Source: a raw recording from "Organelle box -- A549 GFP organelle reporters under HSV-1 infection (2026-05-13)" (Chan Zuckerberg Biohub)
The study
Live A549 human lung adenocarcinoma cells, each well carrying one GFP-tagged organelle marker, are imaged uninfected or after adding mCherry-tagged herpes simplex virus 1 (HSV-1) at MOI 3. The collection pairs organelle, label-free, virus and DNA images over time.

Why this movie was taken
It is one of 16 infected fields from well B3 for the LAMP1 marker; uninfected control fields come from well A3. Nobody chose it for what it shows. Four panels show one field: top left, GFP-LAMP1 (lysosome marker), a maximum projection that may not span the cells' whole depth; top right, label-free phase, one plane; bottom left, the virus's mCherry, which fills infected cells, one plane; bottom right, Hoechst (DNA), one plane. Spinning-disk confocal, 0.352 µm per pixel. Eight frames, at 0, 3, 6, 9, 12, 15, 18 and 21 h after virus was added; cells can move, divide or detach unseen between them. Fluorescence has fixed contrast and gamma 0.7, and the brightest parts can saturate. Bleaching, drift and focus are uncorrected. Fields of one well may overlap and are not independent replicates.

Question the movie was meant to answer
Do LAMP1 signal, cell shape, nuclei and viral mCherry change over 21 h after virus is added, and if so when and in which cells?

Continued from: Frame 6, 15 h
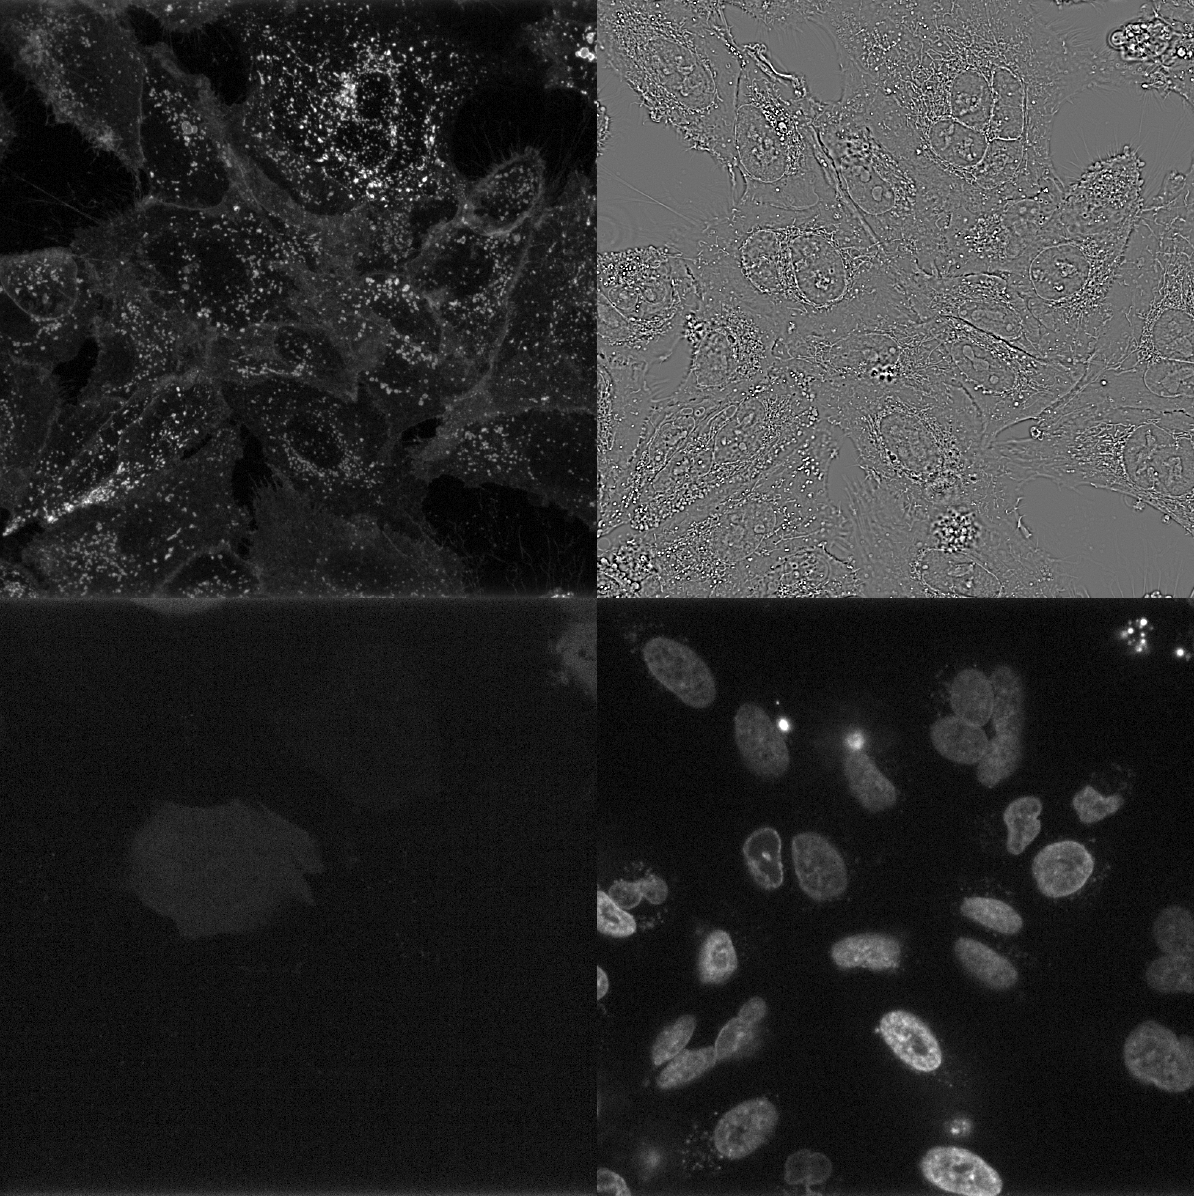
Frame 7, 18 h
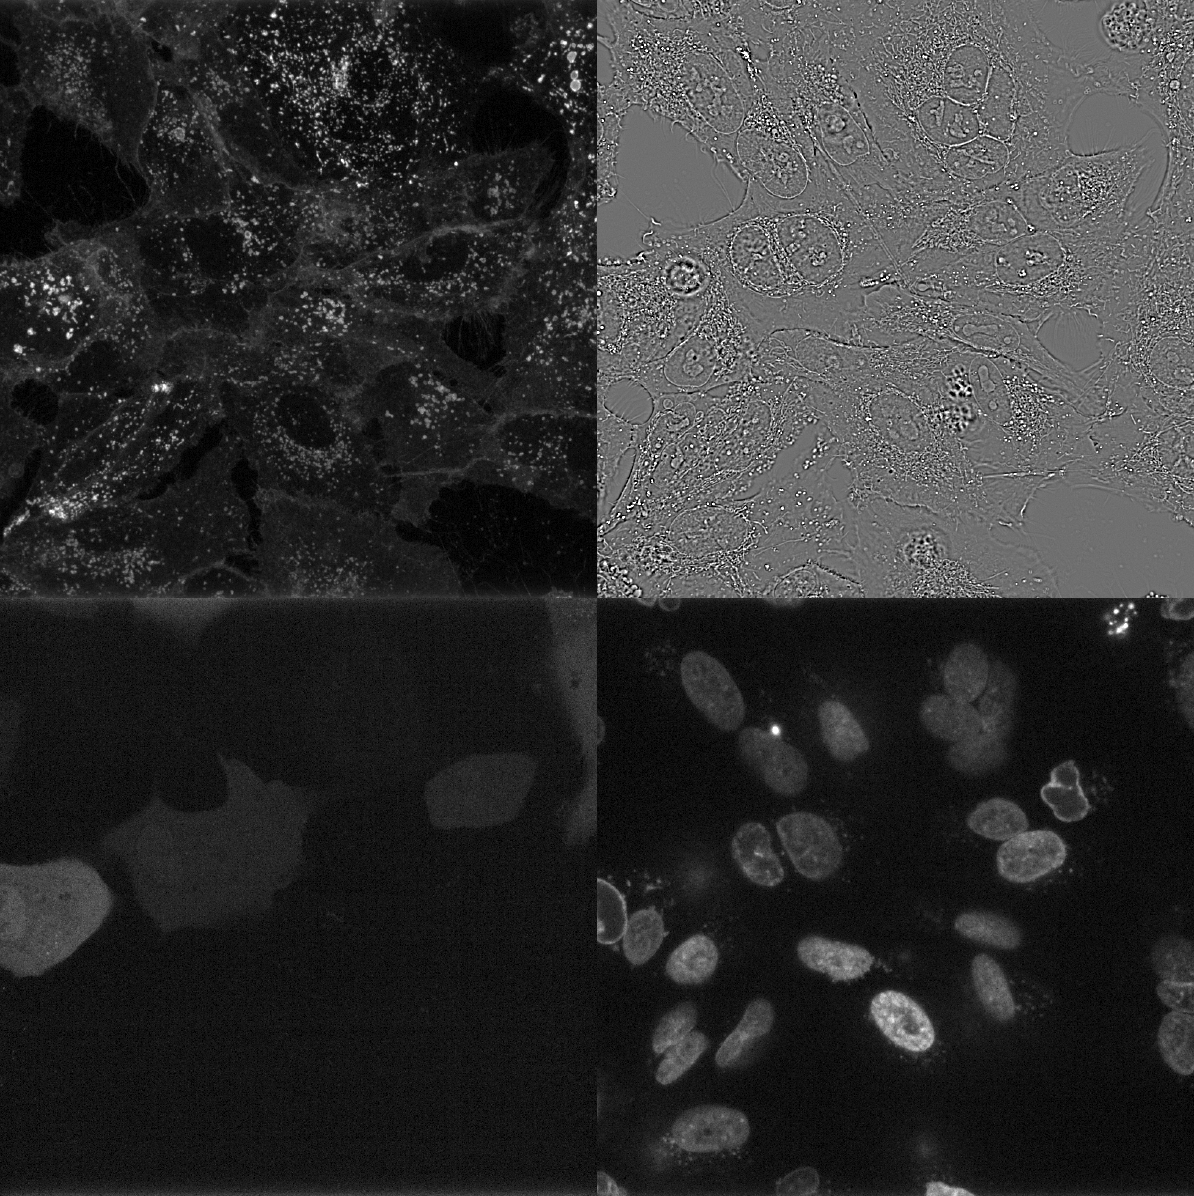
Viral expression is now spreading to more cells, unevenly. The clearest case is right of centre, where a previously dark cell has gained faint mCherry and its lobed nucleus, apparently the textured one seen at 15 h, now has DNA confined to a thin rim. Replication compartments probably pushed the chromatin outward. The brightest mCherry cell, at the left edge, also contains a rim-like nucleus; whether it switched on here or migrated in is unclear. mCherry has also strengthened along the upper-right edge, where another rim-like nucleus appears.

Large LAMP1 bodies now accompany strong expression: the left-edge cell carries big, bright clusters and the upper-right-edge cell round, ring-like ones, perhaps lysosomes swelling, fusing or failing to turn over. The density of large bodies is about 3 per 1000 µm² in the brightest mCherry areas, against 0.2 in mCherry-dark cells here and under 0.1 in uninfected fields. The fainter, first host keeps mostly small puncta, so the change may depend on infection stage.

That host holds a steady mCherry level and extends a process toward the probable fused cell. Its hollow nucleus shows more internal DNA signal; a focus shift could explain this, so hollowing alone cannot stage infection. Many cells remain mCherry-dark and attached. Gaps hold at about 9% of the field, with the large upper-left one somewhat smaller than at 15 h.

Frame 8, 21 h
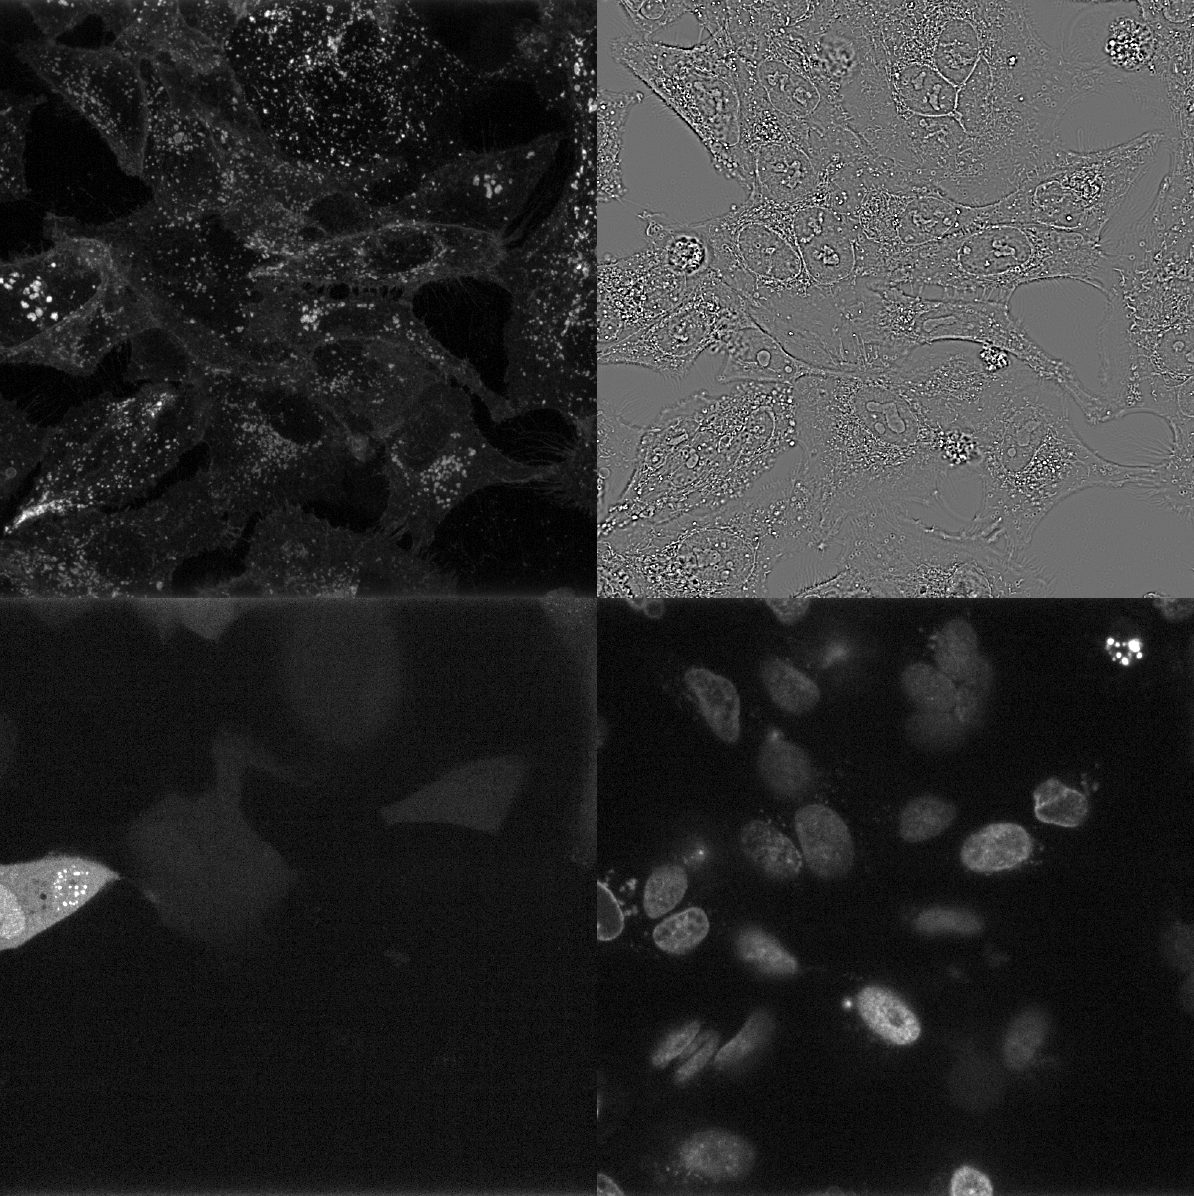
Infection has advanced furthest in the left-edge cell, where mCherry rises sharply while most other expressing cells stay faint. The reporter is enriched over its rim-like nucleus, and new mCherry foci overlie an adjacent nucleus that may share this cytoplasm. The foci could be viral protein assemblies or aggregated reporter; they largely miss the LAMP1 clusters, so lysosomal accumulation is a weaker explanation.

This cell has contracted to a tapered end, and its LAMP1 bodies are large and round. The right-of-centre infected cell now also has a few enlarged LAMP1 bodies, perhaps from lysosome fusion or impaired turnover, but the first host keeps scattered puncta. Both cells' formerly hollow nuclei show more internal DNA signal, so hollowing cannot be a one-way stage marker; focus or nuclear rotation may contribute.

The probable fused cell, faint since 12 h, has about tripled its mCherry, nearly to the first host's level. Its own late expression or fusion with another infected cell could do this; the first host's process now reaches toward it, yet that host has not dimmed. Gaps reach about 15% of the field, also beside mCherry-dark cells, whereas uninfected fields closed or kept filling theirs. Loss of cover therefore accompanies virus addition, but whether dark cells retract through silent infection or their neighbours' pull is unknown.

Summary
A549 cells normally keep GFP-LAMP1 lysosomes mobile on microtubules while the epithelial sheet migrates and its cells divide and die. HSV-1 is known to remodel this system by replicating in the nucleus and displacing host chromatin [PMC6832731].

From 0 to 6 h the cells showed no mCherry; they closed the original gap by 3 h, then began opening small ones, and one mitosis apparently finished. At 9 h mCherry appeared in a left-edge cell and, very faintly, in an upper-right cell in the area of a hollow nucleus. By 12 h the strongly LAMP1-labelled binucleate cell shared lysosomes and faint mCherry with those upper-right neighbours, and by 15 h their nuclei had gathered together, so they very probably fused. A brighter host, with one hollow and one textured nucleus, stayed alive and motile. More cells expressed at 18 h, and by 21 h one left-edge cell was far brighter, contracted and tapered, with large LAMP1 bodies.

Dying cells with beaded DNA appeared from 9 h, some without mCherry. The sheet ended with gaps over about 15% of the field, crossed by probable retraction fibres.

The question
The movie and its controls answer much of it. Viral mCherry is absent through 6 h, starts at 9 h, covers about a quarter of the cell area at 21 h and is strong in only one cell. Chromatin margination accompanies mCherry from 9 h, but later partial refilling, perhaps from focus, makes it an unreliable stage marker. Cover is lost after virus: gaps grew from almost none at 3 to 6 h to 15% here and to 17% and 25% in two other infected fields, while three uninfected fields, sparser at the start, filled in. Large LAMP1 bodies are concentrated in strongly expressing cells (about 3 per 1000 µm² at 18 h, against 0.2 in dark cells and under 0.1 in controls), though the first host keeps scattered puncta. Typical LAMP1 signal over the cells fell by about half in all three infected fields against about a fifth to a quarter in controls; bleaching contributes, but should be similar in both wells. One well per condition, starting density and untracked cells limit causal claims, and the viral cause of individual deaths is unresolved.

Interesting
1. Infected cells probably fuse. Lysosomes and mCherry cross a lost border at 12 h and nuclei cluster by 15 h. The first host may have formed the same way, because its hollow nucleus was not there at 9 h. Some HSV-1 strains with altered gB or gK fuse cells extensively [PMC2453120]; this virus's fusion genotype is unknown here. Fusion would let mCherry enter a cell without expression from its own nuclei. Moderate to high confidence for the 12 h case; test by mixing differently labelled cells, with and without virus or a gB inhibitor, and imaging frequently.

2. Nuclei that seem to share cytoplasm differ. The first host pairs a hollow nucleus with a normal one (12 and 15 h); at 21 h the brightest cell has mCherry foci over one nucleus and diffuse signal over its rim-like neighbour. Late fusion with an uninfected cell, or independent progress in each nucleus, could explain this. Moderate confidence; test with a membrane label, z-stacks, and ICP8 and capsid staining.

3. Most cell area stays mCherry-dark despite MOI 3, while other fields of the well range from about a quarter to over half positive at 21 h. In fibroblasts, a Vero-titrated MOI of 2 gave ICP4 expression in only about half the cells [PMC6570482], so lower effective titre on A549, abortive infection or weak reporter detection are all possible. Test with single-cell viral genome FISH and ICP4 staining.

